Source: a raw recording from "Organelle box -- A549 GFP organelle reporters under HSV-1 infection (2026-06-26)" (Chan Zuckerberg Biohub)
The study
Live human A549 lung adenocarcinoma cells, each well carrying one GFP-tagged organelle marker, are left uninfected or given mCherry-tagged herpes simplex virus 1 (HSV-1) at MOI 3 and imaged by spinning-disk confocal.

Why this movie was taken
It is one of 32 infected fields (wells B5, C5) with the G3BP1 marker; 9 uninfected fields (well A5) are the control. This field is in well C5, with virus added. Top left: GFP-tagged G3BP1, a marker for stress granules, as a maximum projection that may not span the cells' whole depth. Top right: label-free phase reconstructed from brightfield, one plane. Bottom left: the virus's mCherry, which fills infected cells, one plane. Bottom right: Hoechst (DNA), one plane. Seven frames, at 0, 3, 6, 9, 12, 15 and 18 h after virus was added; 0.352 µm per pixel. Cells can move, divide or detach unseen between frames. Fluorescence is shown at fixed contrast with gamma 0.7, and the brightest parts can saturate; bleaching, drift and focus are uncorrected. Fields of one well may overlap and are not independent replicates. The field was not chosen for what it shows.

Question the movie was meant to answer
Do the G3BP1 signal, cell shape, DNA stain and viral mCherry change over 18 h after virus is added, and if so when and in which cells?

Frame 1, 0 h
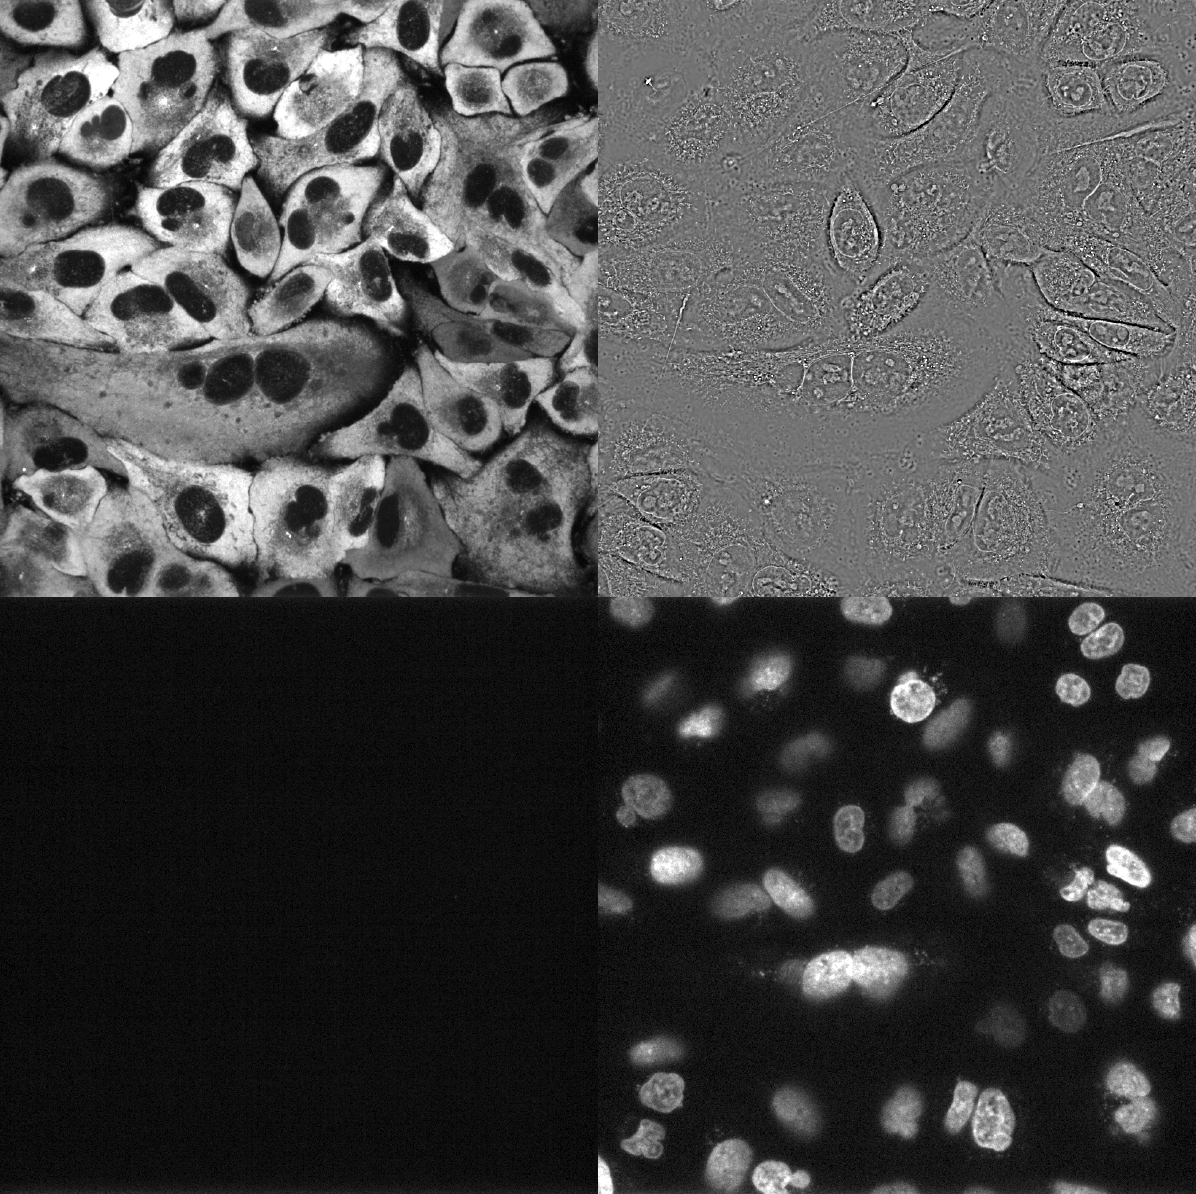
These A549 cells are unstressed and still translating normally, judging by G3BP1, which is spread through the cytoplasm and almost absent from the nuclei. G3BP1 is an RNA-binding protein. In other work, when translation initiation stalls, for instance after double-stranded RNA activates PKR and eIF2α is phosphorylated, mRNAs released from ribosomes bind G3BP1 and condense with it into stress granules. HSV-1 transcribes and copies its DNA in the nucleus, producing RNA that can trigger PKR, but it also carries countermeasures: Us11 and ICP34.5 oppose the PKR pathway, and the vhs nuclease degrades mRNA. The experiment asks which side prevails, and whether G3BP1 condenses, redistributes or stays diffuse.

At 0 h no cell has mCherry above background, as expected before viral genes are expressed; this cannot show whether virions have already bound or entered. The cells form a nearly continuous, flat, spread layer, with Hoechst-stained nuclei that are mostly smooth and oval. Several are lobed or paired, and one giant cell holds two large nuclei and a smaller body, probably a micronucleus; such abnormalities predate infection and are common in this tumour line. G3BP1 level varies between cells, and a few contain small bright specks, too sparse to indicate a general stress response.

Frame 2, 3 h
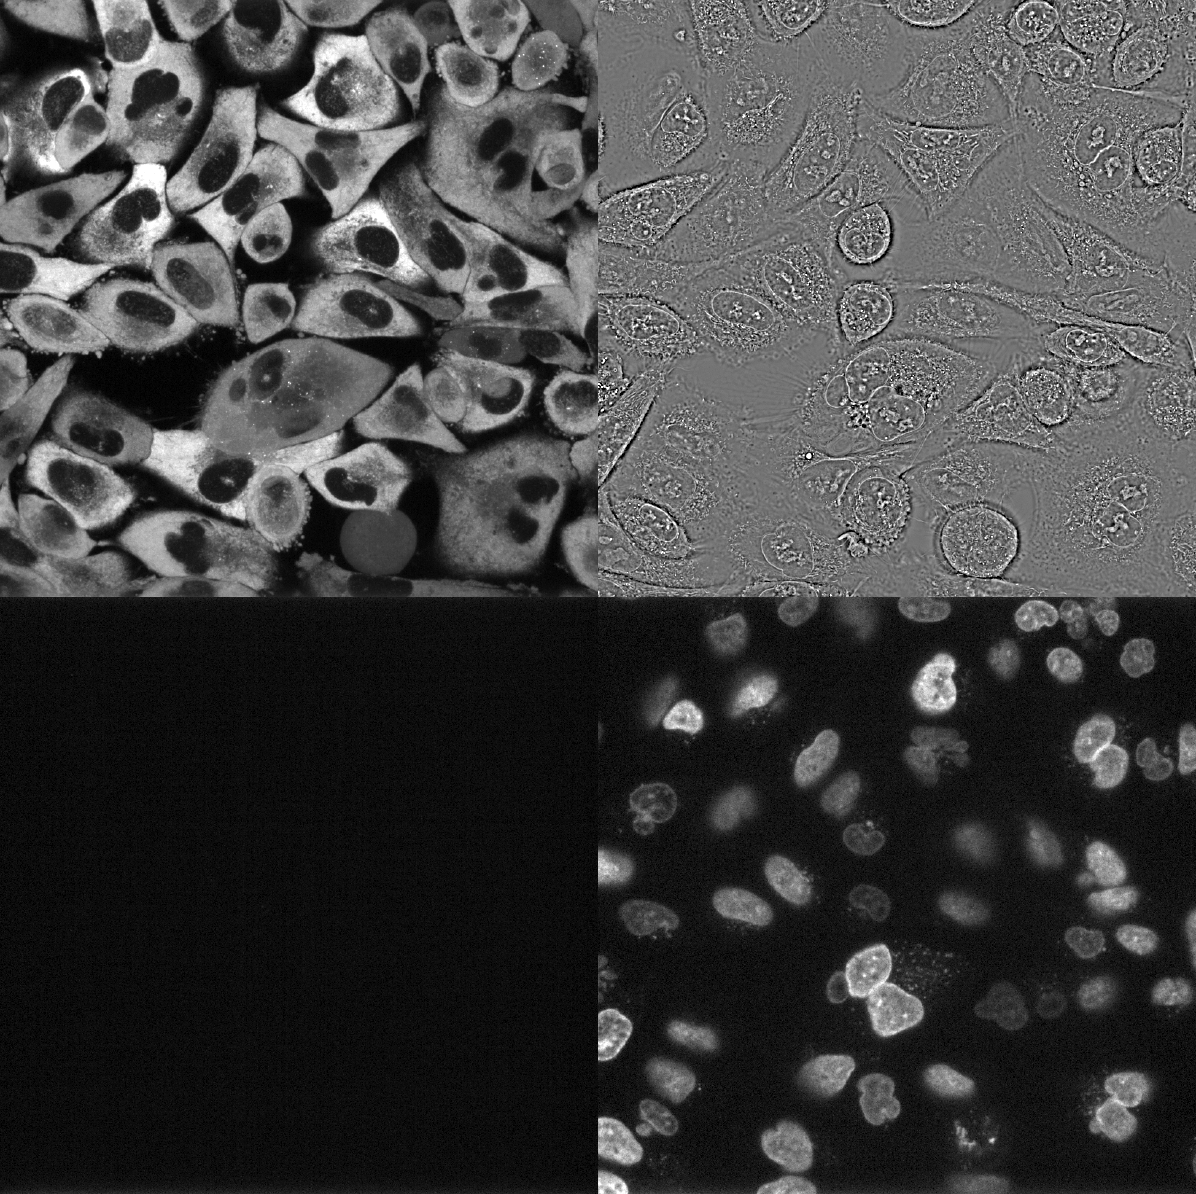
The cells are contracting and losing part of their spread area before any reporter is detectable: mCherry is still at background at 3 h, yet cell cover falls from about 93% to 84% of the field. The giant cell has pulled in its long flank, its paired nuclei and probable micronucleus now sit in a compact body, and bare gaps separate neighbours whose edges carry small beads, probably remnants of retraction. HSV-1 remodels the cytoskeleton in other work (PMC2882321), so early infection could cause this. Three uninfected fields spread over the same three hours, which argues against routine handling, but they are sparser, and one infected field in another well was still spreading, so the cause is not settled.

Most cells still hold G3BP1 diffuse in the cytoplasm, so there is no general stress-granule response. The giant cell has gained scattered bright puncta, possibly small granules, though its thickening could also bring more specks into the projection. One small, beaded cell without mCherry also holds bright puncta. Thickening likewise probably explains fainter nuclear shadows in rounded cells.

One large sphere is in mitosis: its Hoechst signal is a set of condensed, scattered clumps, and G3BP1 fills it evenly, as expected once the nuclear envelope has broken down.

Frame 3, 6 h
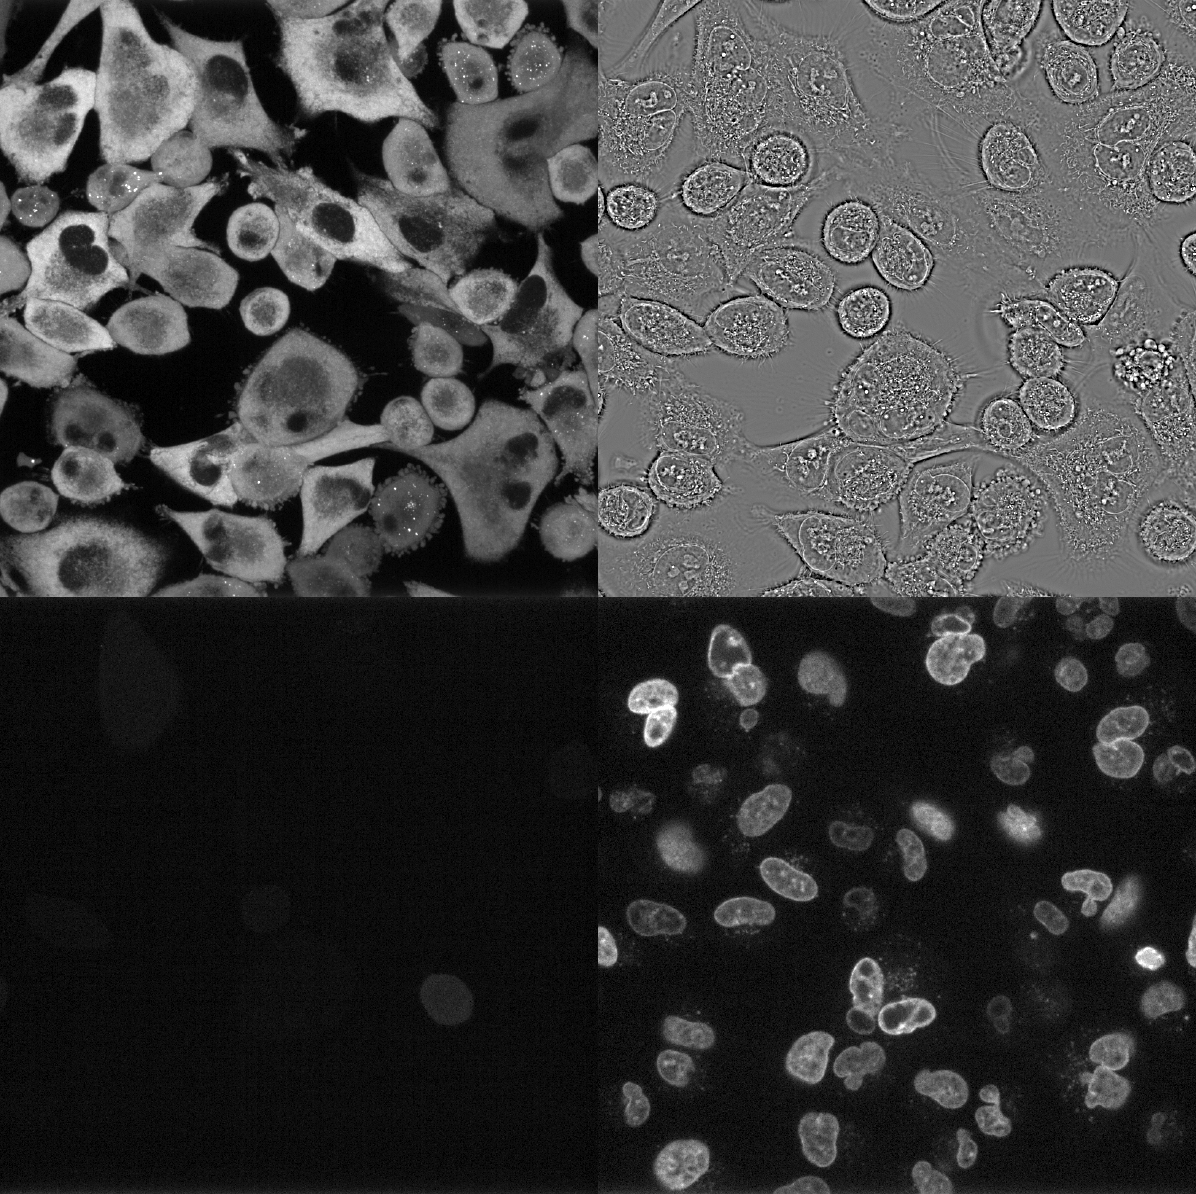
Viral gene expression has become detectable in a few cells by 6 h: mCherry is clearest in one small rounded cell and only faint in several others, including a large cell that is still well spread and, barely above background, the giant cell. Rounding therefore does not track reporter level, although lack of mCherry does not exclude early infection. Contraction has spread through the layer, turning many cells into spheres with retraction beads; uninfected cells keep spreading at this stage, so the virus inoculum is the likelier cause.

G3BP1 stays diffuse in the clearest mCherry-positive cell. A minority of cells, mostly rounded and without obvious mCherry, now hold bright puncta, probably stress granules. The giant cell has lost its prominent puncta, so those were transient or are no longer captured.

The giant cell's nuclei now have Hoechst-poor interiors with bright rims, as do a few others. One of these belongs to an upper-left cell with no detectable mCherry; another, a small nuclear lobe, lies under faint mCherry specks. Expanding viral replication compartments push chromatin to the nuclear edge in other work (PMC6832731) and could produce this, though nucleoli or a changed focal plane could contribute. One cell with a compact, bright nucleus and blistered body is probably dying.

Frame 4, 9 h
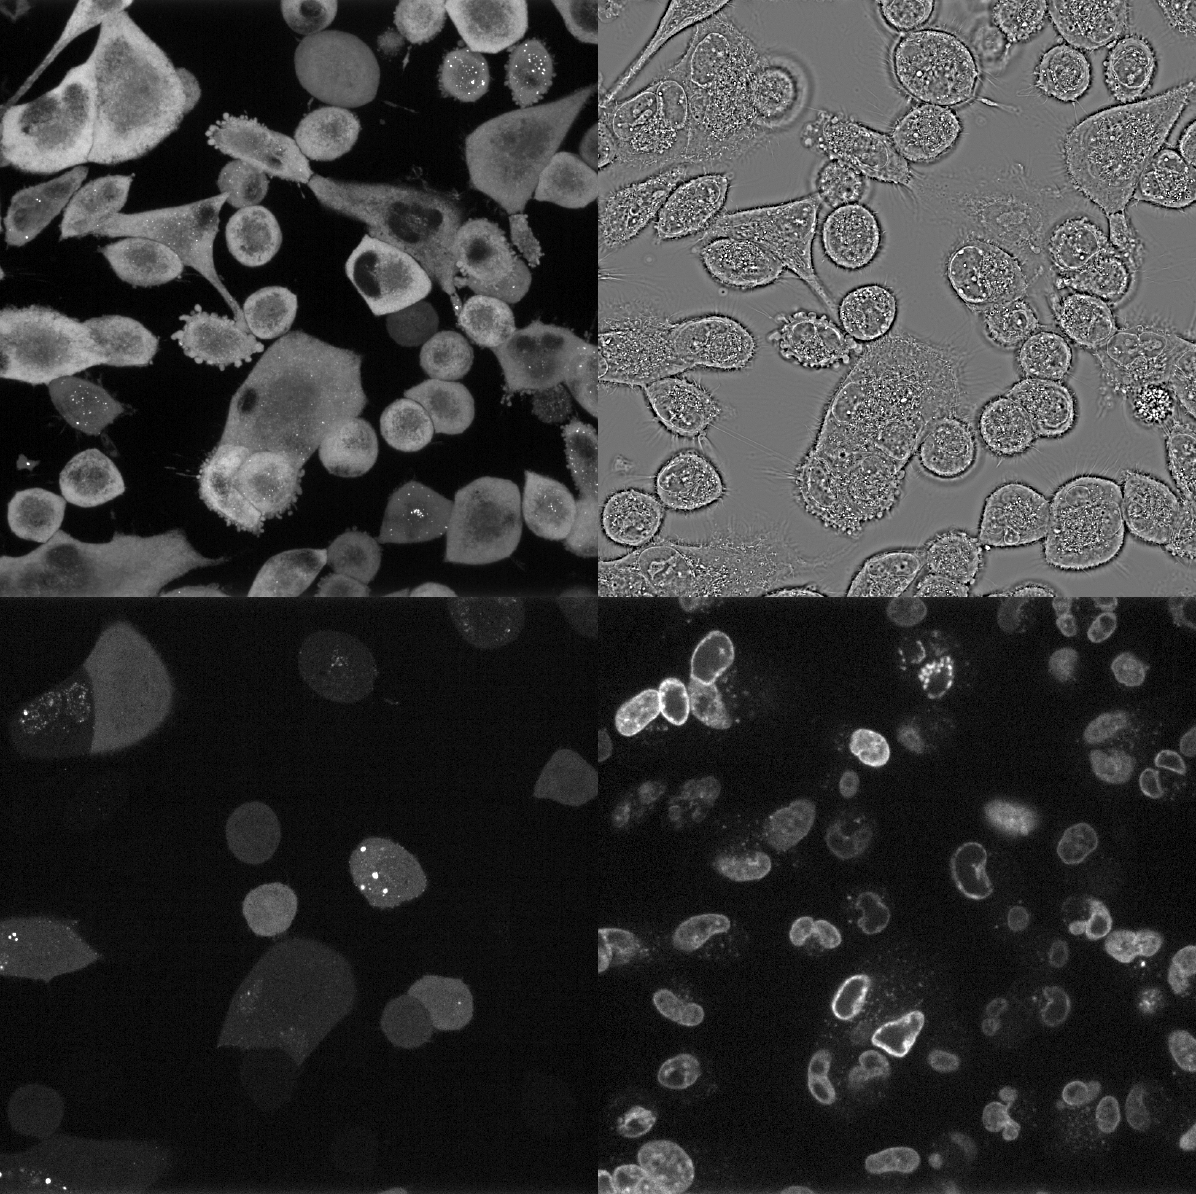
Viral gene expression is now established in about a third of the cells (16 of 50 measured nuclei), both spread and round. Several that were faint at 6 h have brightened, the giant cell among them. In several infected cells mCherry also forms foci over the nucleus, probably viral protein collecting at replication or assembly sites.

Chromatin displacement now tracks the reporter: Hoechst-poor nuclei with bright rims occur in 13 of 16 mCherry-positive nuclei but only 6 of 34 without detectable mCherry, and almost never in uninfected fields. That strengthens the case for replication compartments pushing chromatin outward. One focus-bearing cell has rounded into a smooth sphere with coarse, beaded chromatin around hollow interiors and no G3BP1 nuclear shadow; mitosis, death or virus-driven chromatin clumping could explain that.

G3BP1 stays largely diffuse in the brightest mCherry cells, while prominent granules remain in a minority without obvious mCherry. Viral suppression of PKR signalling could produce this split, as could a stress response that blocks viral expression; the giant cell's fine specks make the division imperfect.

Most cells are round or compact and cover only about 58% of the field. Nuclear numbers have not fallen, so contraction more than detachment exposes the substrate. The giant cell has elongated. The blistered cell's bright nucleus has become faint and speckled, supporting death.

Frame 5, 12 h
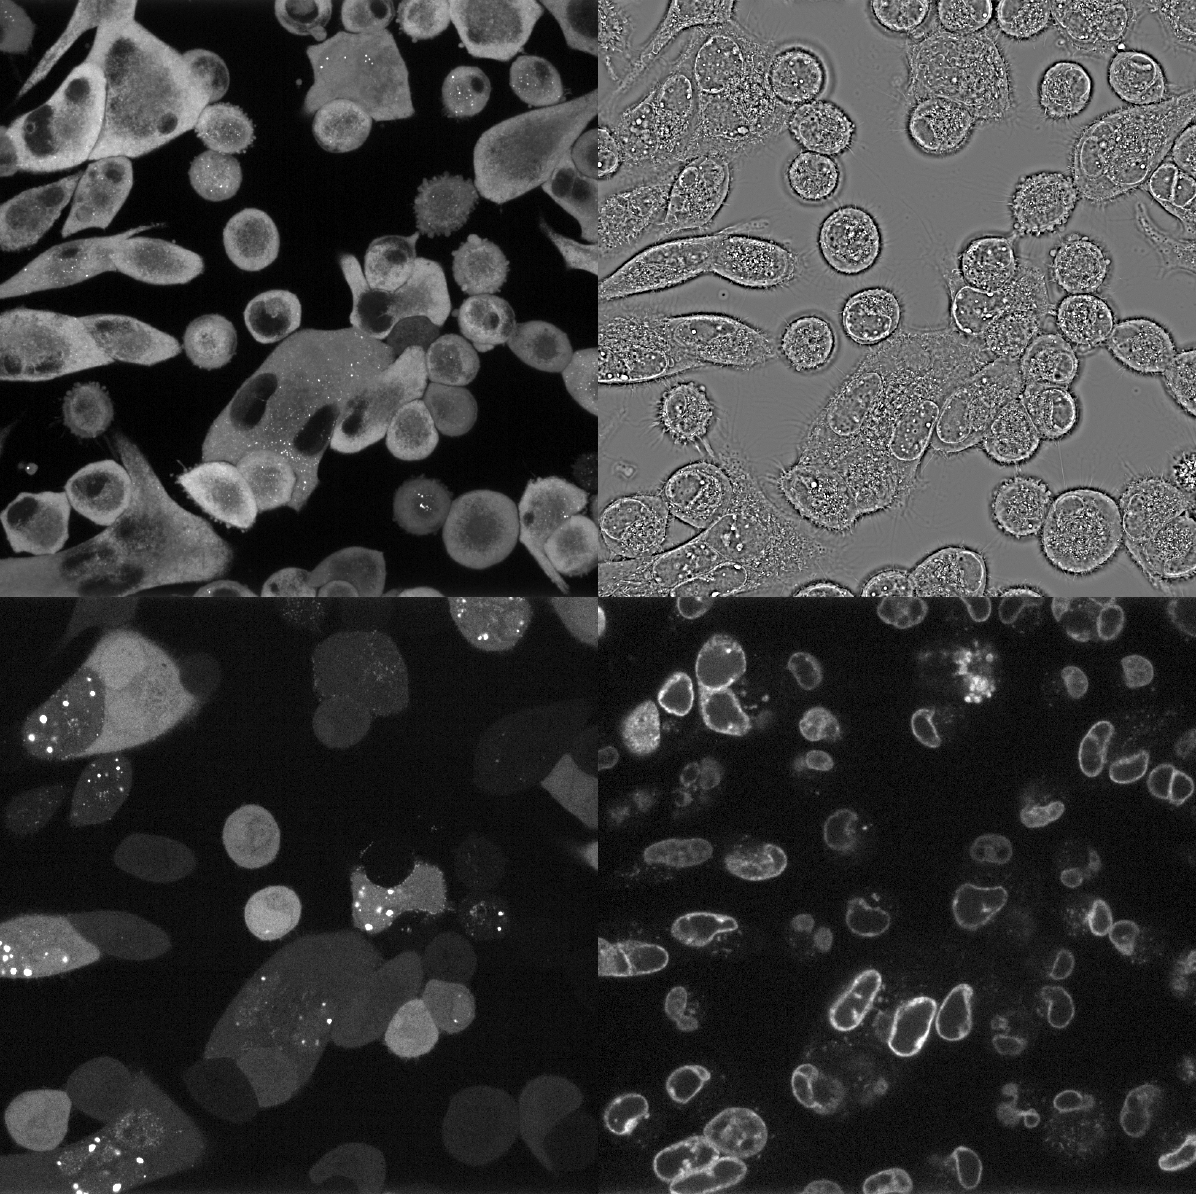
Viral gene expression has spread to most cells and intensified by 12 h: about three quarters of measured nuclei now show at least faint mCherry, and earlier positives are brighter, so infection is advancing asynchronously. Foci have grown larger and brighter in several cells, mostly over or beside nuclei; in the giant cell some lie between its nuclei, so not all foci are nuclear. Rimmed, Hoechst-poor nuclei are now the majority, about 60%, strengthening the case for expanding replication compartments.

Infection has not produced a general stress-granule response: the brightest mCherry cells still hold G3BP1 mostly diffuse, and at least two round cells without obvious mCherry keep granules. One of their granular neighbours has lost most of its own. The giant cell, though mCherry-positive, has gained many small puncta while flattening, and the faintly positive cell with beaded chromatin has gained a few bright ones, so suppression is incomplete if these are stress granules.

The giant cell's respreading shows that rounding is partly reversible. The cell with beaded chromatin has apparently flattened too, with clumped DNA and no G3BP1 nuclear shadow, suggesting failed mitosis rather than simple death, though virus-driven chromatin clumping remains possible.

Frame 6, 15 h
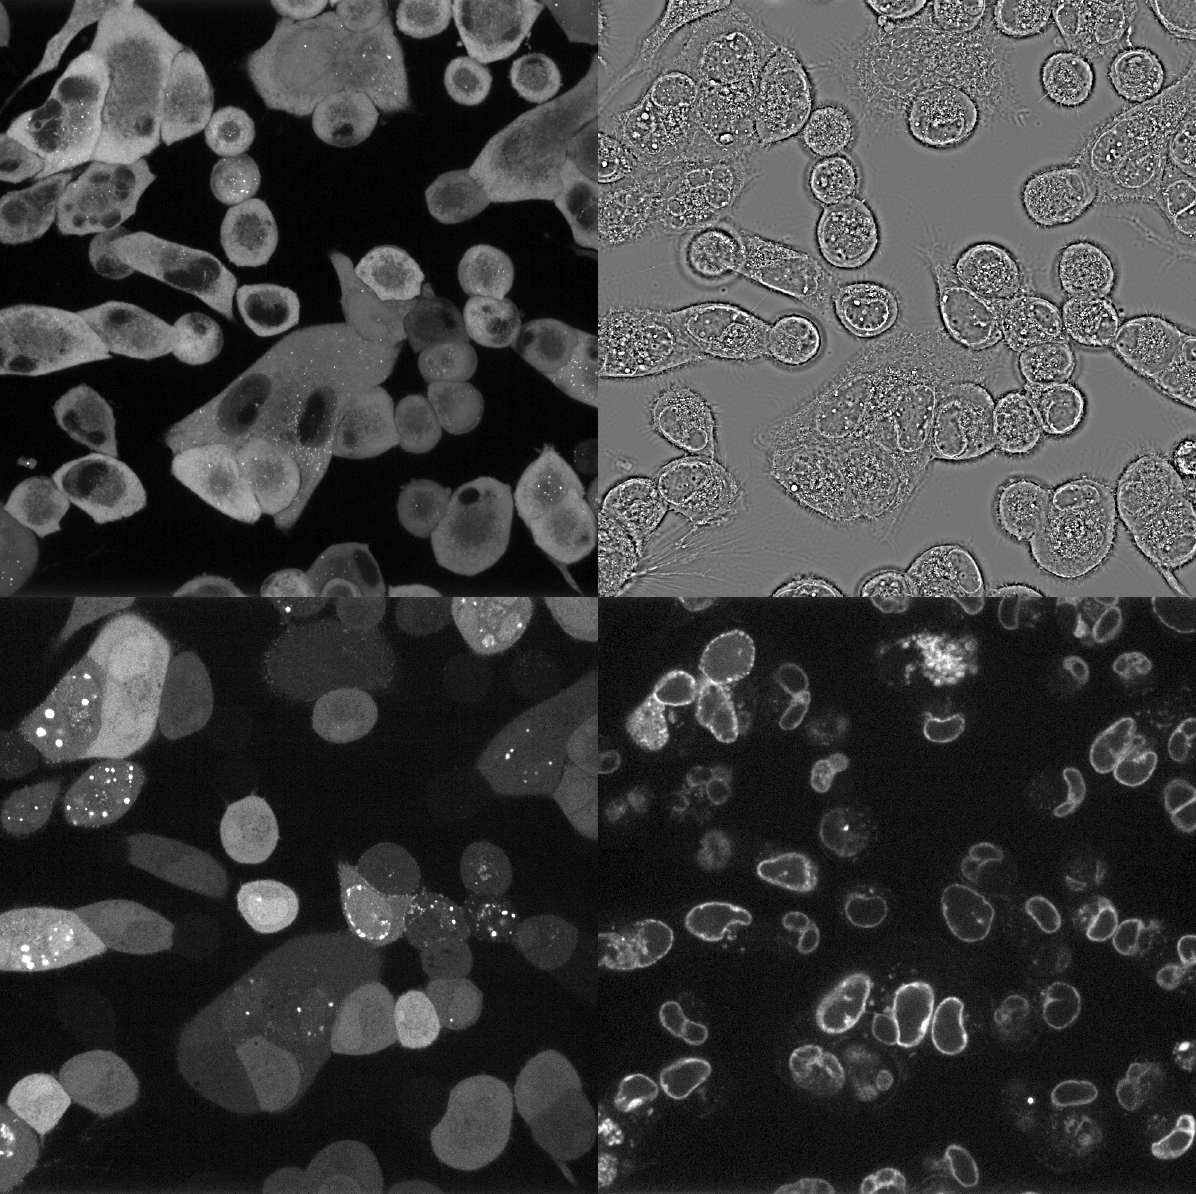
Viral gene expression keeps climbing in cells that were faint at 12 h: several, including the large cells near the field's margins, are clearly brighter in mCherry. More cells carry foci, and in one contracted cell the foci now line the nuclear edge, consistent with assembly at or near the nucleus but not proof of it. Rimmed nuclei have risen to nearly 80%.

G3BP1 has not shifted into widespread granules. The round cell's prominent cluster has almost gone, and the upper-right pair of round cells has also lost most granules. In all three, mCherry has just risen above background, so granule loss coincides with the first sign of viral expression; which causes which is open. Another sphere, still close to dark, shows brighter puncta, the giant cell keeps its specks, and a focus-bearing upper-left cell has gained G3BP1 puncta despite strong infection. In two increasingly compact infected cells, G3BP1 has dimmed and its nuclear shadow has faded; protein loss or nuclear entry could explain this, as could cytoplasm covering the nucleus in projection.

Shape changes run both ways: spiky spheres have smoothed and one has respread, while a large focus-bearing cell has withdrawn to the field edge, leaving retraction fibres. The cell with clumped DNA has spread further, which argues against its having died.

